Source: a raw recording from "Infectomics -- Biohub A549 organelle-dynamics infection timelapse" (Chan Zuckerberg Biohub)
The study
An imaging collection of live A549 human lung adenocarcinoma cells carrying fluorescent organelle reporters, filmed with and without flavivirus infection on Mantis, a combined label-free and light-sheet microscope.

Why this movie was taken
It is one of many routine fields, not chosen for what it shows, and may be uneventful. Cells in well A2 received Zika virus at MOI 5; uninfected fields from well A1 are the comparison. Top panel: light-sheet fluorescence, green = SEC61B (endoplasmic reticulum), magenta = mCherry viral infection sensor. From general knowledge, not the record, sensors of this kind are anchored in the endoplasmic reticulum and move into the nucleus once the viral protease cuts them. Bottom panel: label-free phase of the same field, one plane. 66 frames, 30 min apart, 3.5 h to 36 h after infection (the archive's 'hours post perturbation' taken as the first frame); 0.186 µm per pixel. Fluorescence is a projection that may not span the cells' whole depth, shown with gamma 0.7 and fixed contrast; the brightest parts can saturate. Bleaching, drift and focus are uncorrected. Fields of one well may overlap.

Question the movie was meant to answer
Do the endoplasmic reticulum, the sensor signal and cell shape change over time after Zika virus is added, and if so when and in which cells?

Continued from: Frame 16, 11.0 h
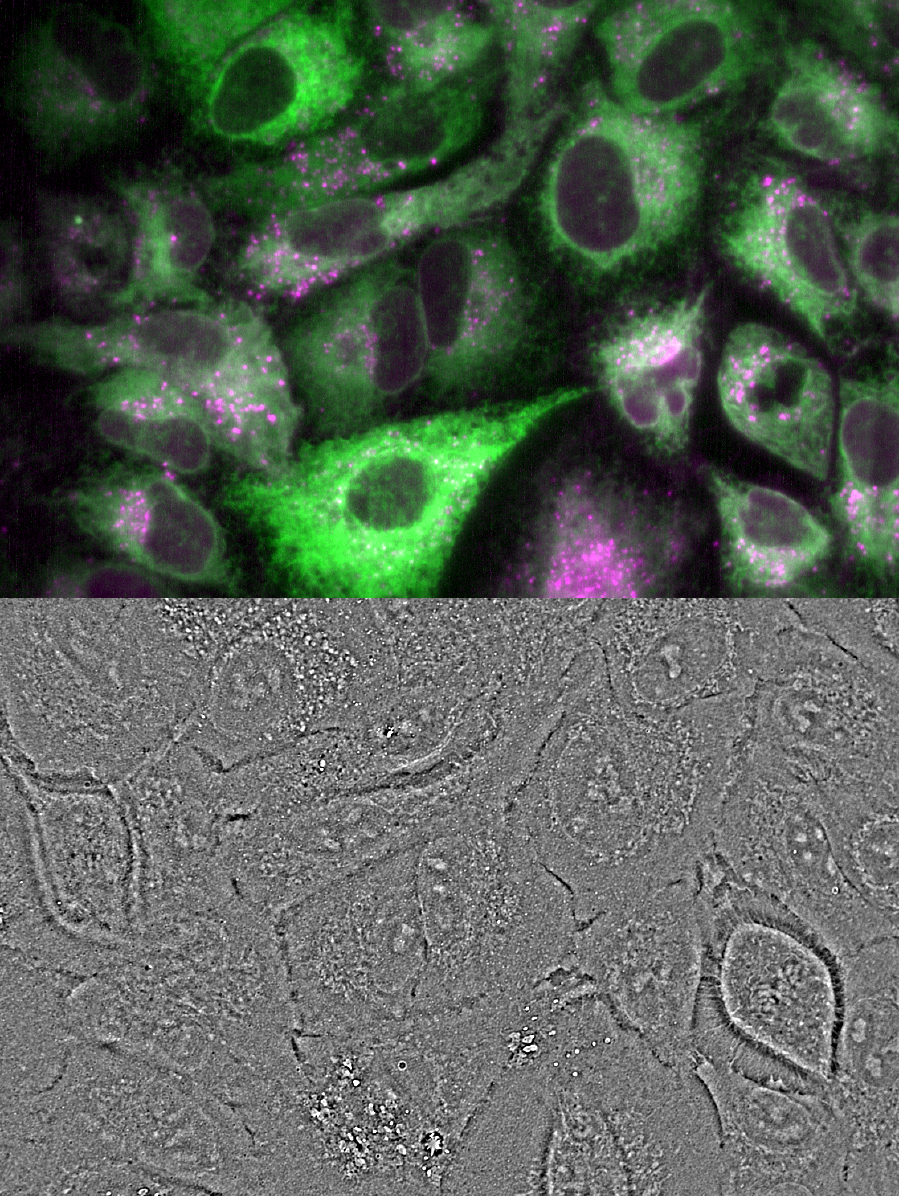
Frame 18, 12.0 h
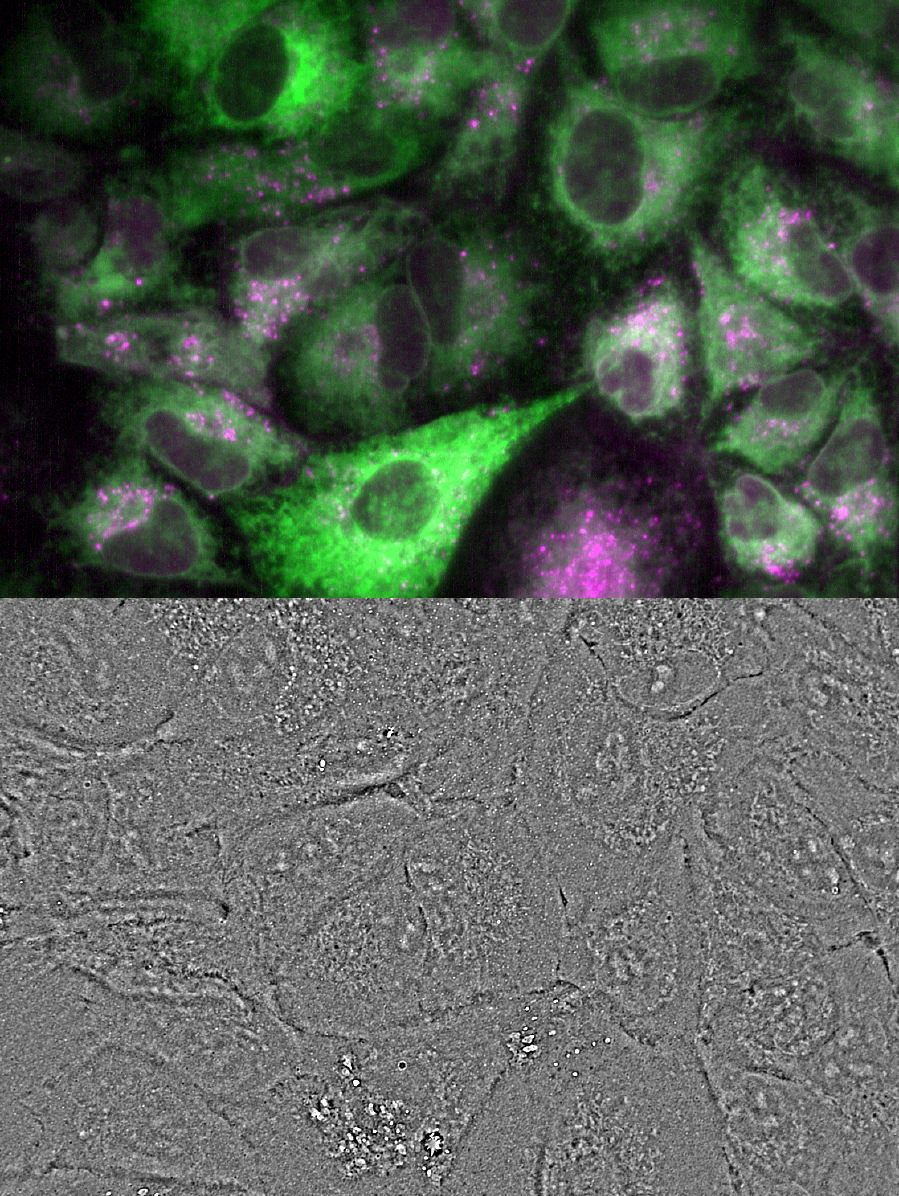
Both cells that had rounded up complete division, so mitosis in this well still runs to completion around 12 h. By 11.5 h the right-hand cell is two compact daughters, each with clustered sensor puncta, and SEC61B already encloses an oval nucleus in the lower one. By 12.0 h both have spread into the space their mother vacated; the upper daughter's nucleus is hard to make out, perhaps beneath ER and puncta. At the left edge, phase shows two refractile daughters at 11.5 h that flatten by 12.0 h.

The abnormal daughter draws in its spiky edges and becomes rounder, while its nuclear lobes gather into a tighter cluster. The lobes may therefore be connected, which weakens my missegregation reading without excluding it. Its nuclear sensor does not climb further.

The elongated upper central cell loses its long arm and its nucleus shortens, so that stretching was reversible. Elsewhere the ER keeps its layout and no nucleus clearly gains sensor, leaving protease activity undetected.

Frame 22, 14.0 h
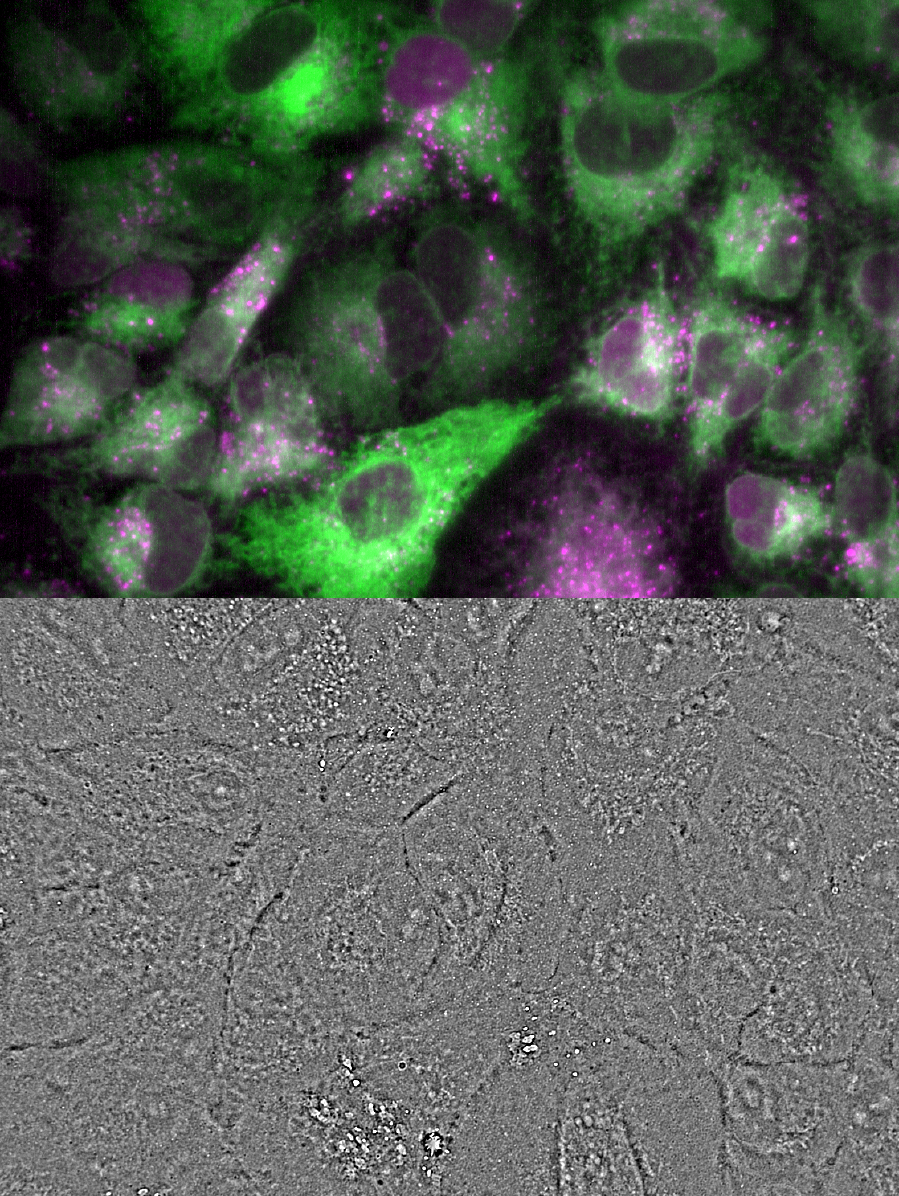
Zika protease activity now becomes detectable in some cells: sensor fills their nuclei evenly, as expected when cleavage frees mCherry from the ER. The left-hand cell's nucleus brightens from 12.5 h and stands out by 13.0 h. An upper central nucleus follows at 13.0 to 13.5 h, as does a two-lobed nucleus at lower right by 13.5 h. The abnormal daughter's nucleus also gains signal by 14.0 h, so its earlier rise may have been genuine. The two-lobed nucleus belongs to its sister from the 6.5 h division, so both daughters of one mother turn positive close together; she may have been infected before dividing, or the sisters simply share susceptibility and sensor level. Nuclei in the central pair stay dark, arguing against a field-wide imaging change; uneven infection timing or sensor expression could explain the difference.

SEC61B forms a dense patch beside the left-hand and lower-right positive nuclei, possibly replication-related ER, but the bright upper-left cell has a similar patch beside a dark nucleus, so the link is unproven.

Division continues meanwhile: a left-hand cell rounds at 12.5 h and becomes two daughters by 13.0 h. One probably becomes the narrow, elongated cell seen from 13.5 h.

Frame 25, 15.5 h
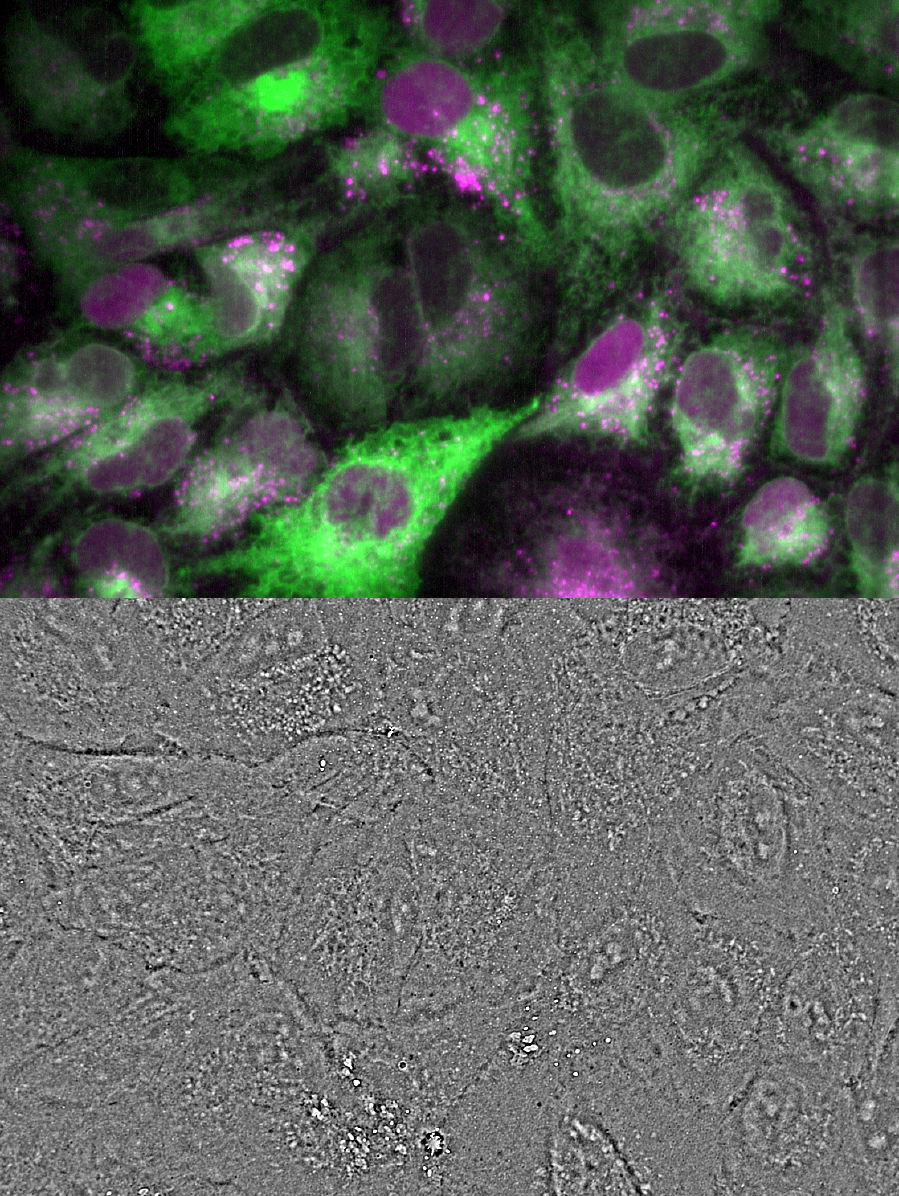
Protease activity seems to be building in cells already positive, and sensor becomes clearer in a few more nuclei. The left-hand and upper central nuclei stay bright. The brightest lower-central cell joins them: its nuclear sensor, flat until about 11 h, is now nearly double that level. The strongest gain is in the small, multilobed cell I take to be the abnormal daughter: its separate-looking lobes brighten by 14.5 to 15.0 h, then become one smooth, evenly filled oval by 15.5 h. That fast merging suggests the lobes were connected, so my missegregation reading now looks unlikely. Dense SEC61B filled the cleft between them and ends up beside the nucleus, so crowded perinuclear organelles may have been indenting it.

The neighbour to its right also smooths to an oval, while a dim upper-right nucleus becomes lobed, so lobing does not track sensor entry. The large SEC61B-poor cell shows a sensor-positive nucleus from 14.5 h, though shifting focus may have uncovered it. The central pair stay dark. The upper-left cell's ER patch becomes more compact without nuclear sensor, so it still cannot be read as infection. No cell rounds for mitosis.

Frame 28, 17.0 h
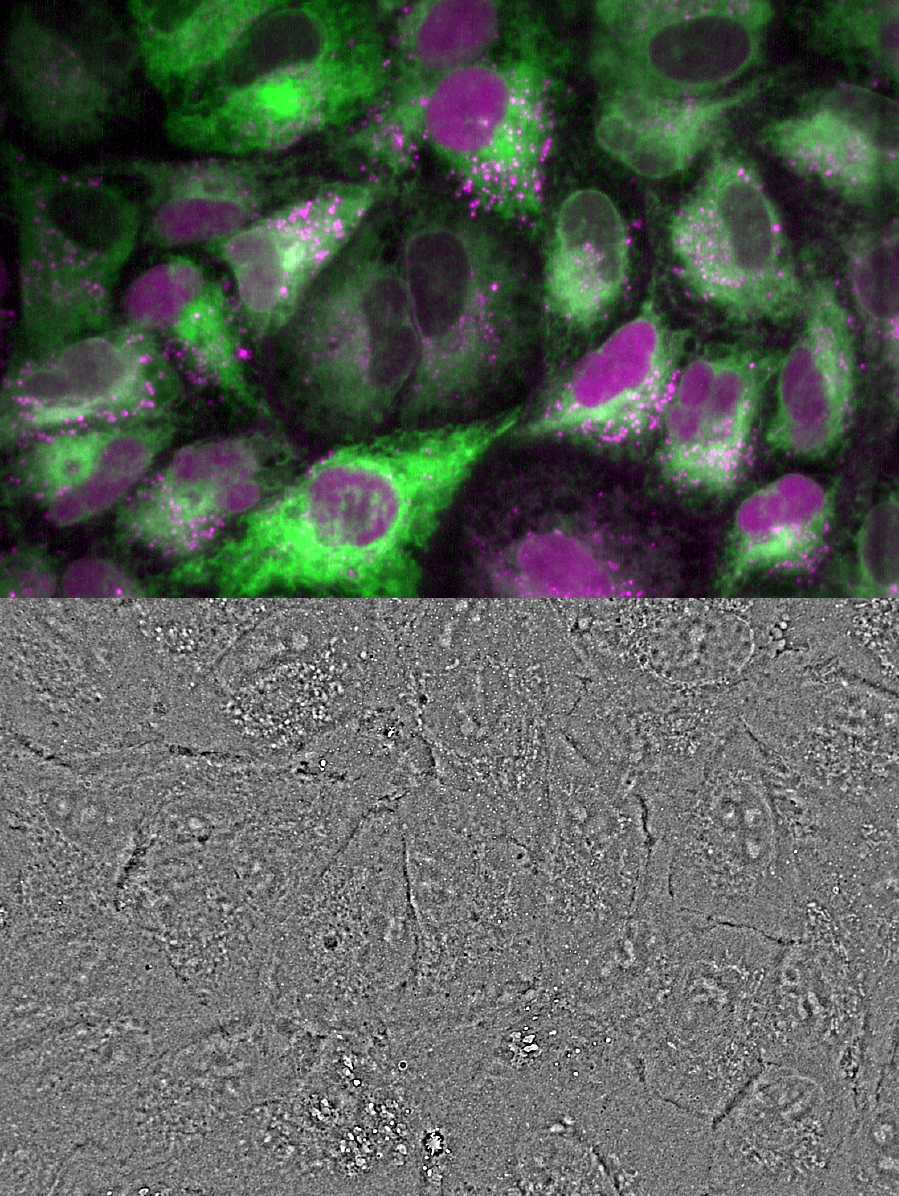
Protease activity and division now run side by side in different cells. The upper-right cell with a large, sensor-dark nucleus enters mitosis by 16.0 h: it pulls in behind a refractile border, leaves retraction fibres and clears SEC61B from an irregular chromosome area. It is two daughters by 16.5 h, and both have enclosed, still sensor-dark nuclei by 17.0 h. No clearly sensor-positive cell rounds up, but this is too few cells to infer a block.

Sensor strengthens in the two-lobed lower-right nucleus, its lobed neighbour above and the narrow left-hand cell's nucleus, consistent with continuing cleavage. The lobed neighbour and the cell to its right are the daughters of the 11.5 h division; both are rising, so again sisters turn positive together. The large SEC61B-poor cell's nucleus also becomes distinct, partly through better focus.

The former abnormal daughter's nucleus is indented again, so its smoothing at 15.5 h was only temporary. Dense SEC61B presses against several positive nuclei; other studies link Zika's perinuclear replication factories to nuclear deformation, but lobing here also occurs without nuclear sensor. The upper-left ER patch loosens, and the central pair stay dark.

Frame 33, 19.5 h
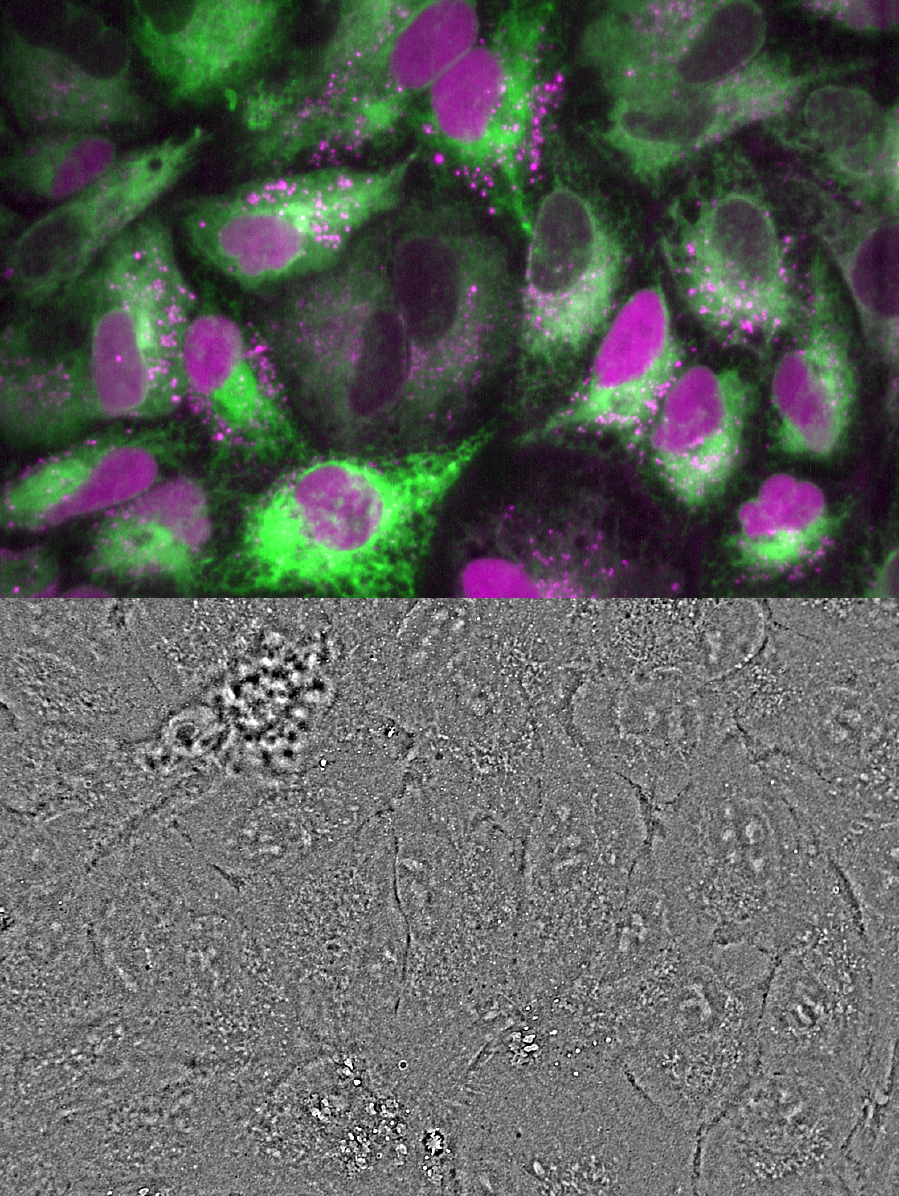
The bright upper-left cell dies abruptly. At 18.5 h it is still spread, with dense ER beside a sensor-dark nucleus; by 19.0 h it has collapsed, its SEC61B confined to a shrunken body and phase showing a coarse mass of blebs or vacuoles. By 19.5 h only scattered SEC61B fragments remain, suggesting membrane breakdown. Apoptosis and vacuolating or lytic death are both possible. Without detectable cleavage beforehand, viral killing is unproven, though low sensor expression could hide infection. Neighbours move into the gap, including a left-hand cell that becomes spindle-shaped.

Protease activity spreads to more cells. Two previously faint left-hand nuclei, including the lobed one left of the central pair, gain sensor gradually from about 18.0 h; both cells stay spread. The lobed right-hand nucleus brightens as it consolidates toward an oval, while its lower-right neighbour becomes more lobed, so cleavage does not fix nuclear shape. The central pair stay dark, so cells still differ widely.

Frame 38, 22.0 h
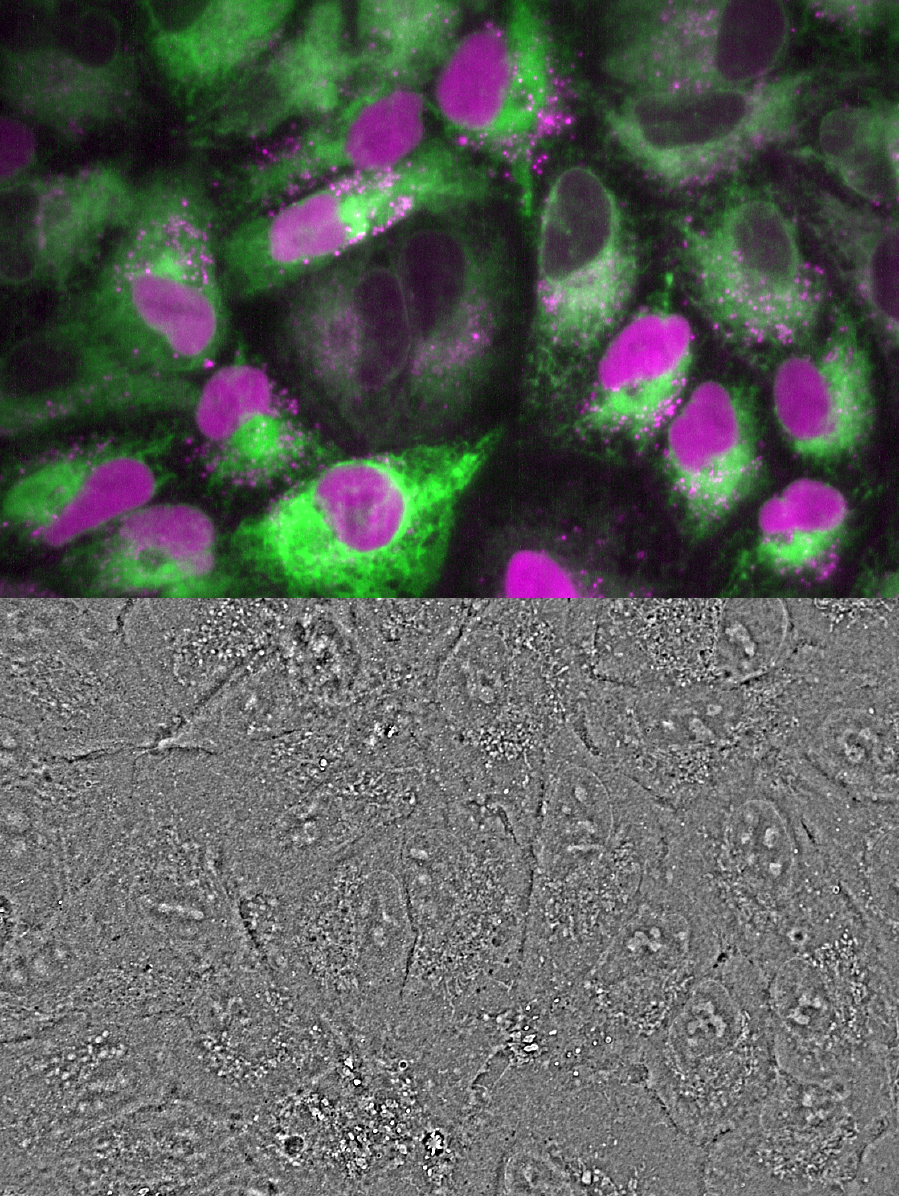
Infected-looking cells now seem to reorganise their ER around the nucleus. In the lobed cell left of the central pair, SEC61B condenses from a loose perinuclear haze into a compact patch between 20.0 and 21.0 h, ringed by sensor puncta, and the facing side of the nucleus flattens. The left-hand sensor-positive cell keeps a similar ball set into its nucleus, and a right-hand positive nucleus changes from a smooth oval to indented as dense ER gathers beneath it. Sensor-dark neighbours keep a looser ER mesh, which strengthens the link to infection. These patches resemble the main replication compartments that Zika builds elsewhere by merging ER clusters beside the nucleus, a movement reported not to need microtubules or actin (PMC10754076), although SEC61B alone cannot show replication.

Positive cells remain spread and motile: one upper central cell separates from its neighbour and its nucleus moves toward the gap left by the dead cell, whose refractile remains largely disappear by 20.0 h. Nuclear sensor persists, with modest gains at right. The central pair stay dark, and no cell divides.

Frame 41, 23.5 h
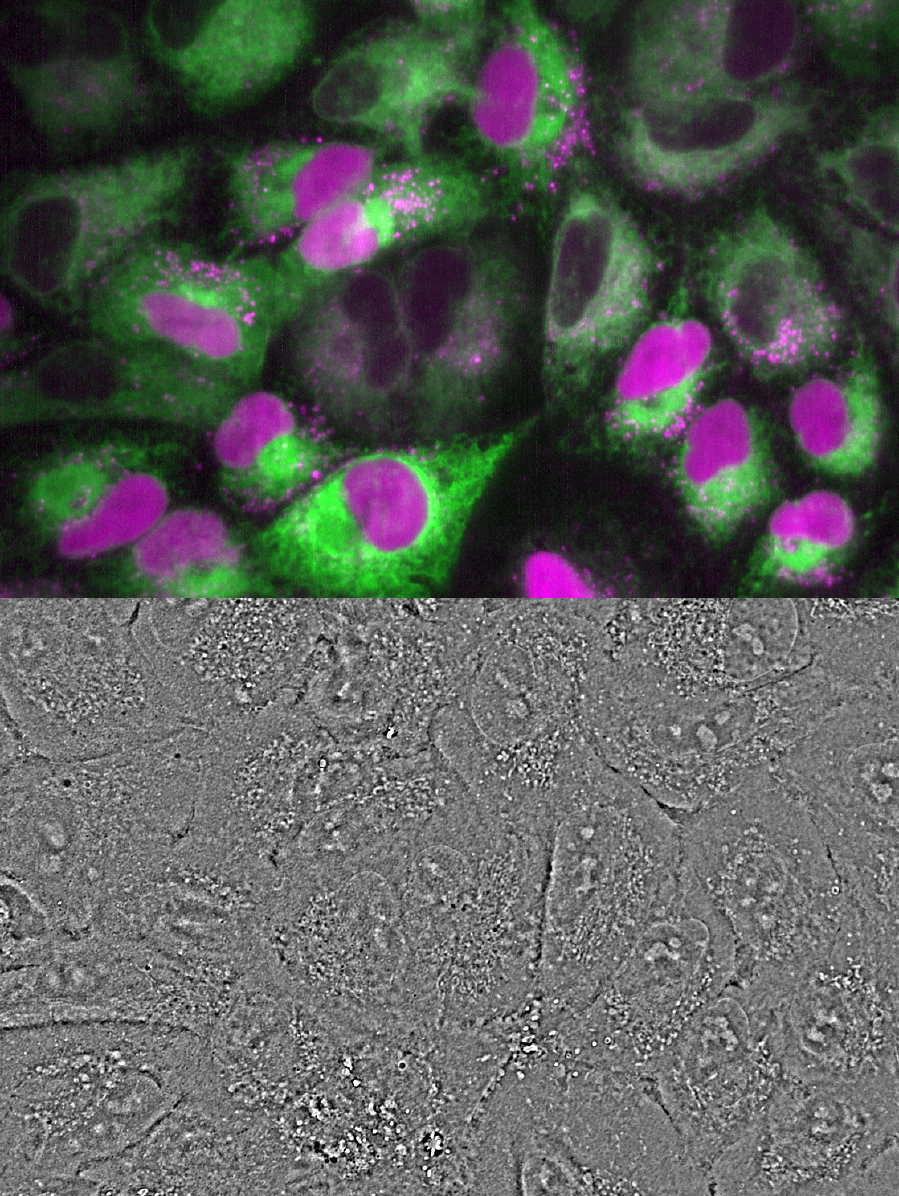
Virus-positive cells continue to consolidate dense ER beside their nuclei. In the brightest lower-central cell, the loose-edged SEC61B patch becomes a smoother, better-defined mass by 23.5 h, and the adjoining nuclear edge flattens while the outer ER keeps its mesh. The left-hand positive cell's nucleus turns and lengthens as ER and sensor puncta gather along one side. This fits crowding by replication-related membranes, although cell movement could also reshape these nuclei.

The sensor-dark cells show that shape change and puncta clustering are not specific to detectable cleavage. In the central pair, the left nucleus becomes waisted, and the neighbouring dark nucleus to the right narrows within loose ER. In another right-hand dark cell, scattered puncta cluster beside and over the nucleus by 23.5 h, perhaps through transport toward the centrosome, without a convincing nuclear rise.

The two upper positive cells stay motile: their nuclei move together until they touch or overlap. No cell divides or dies.

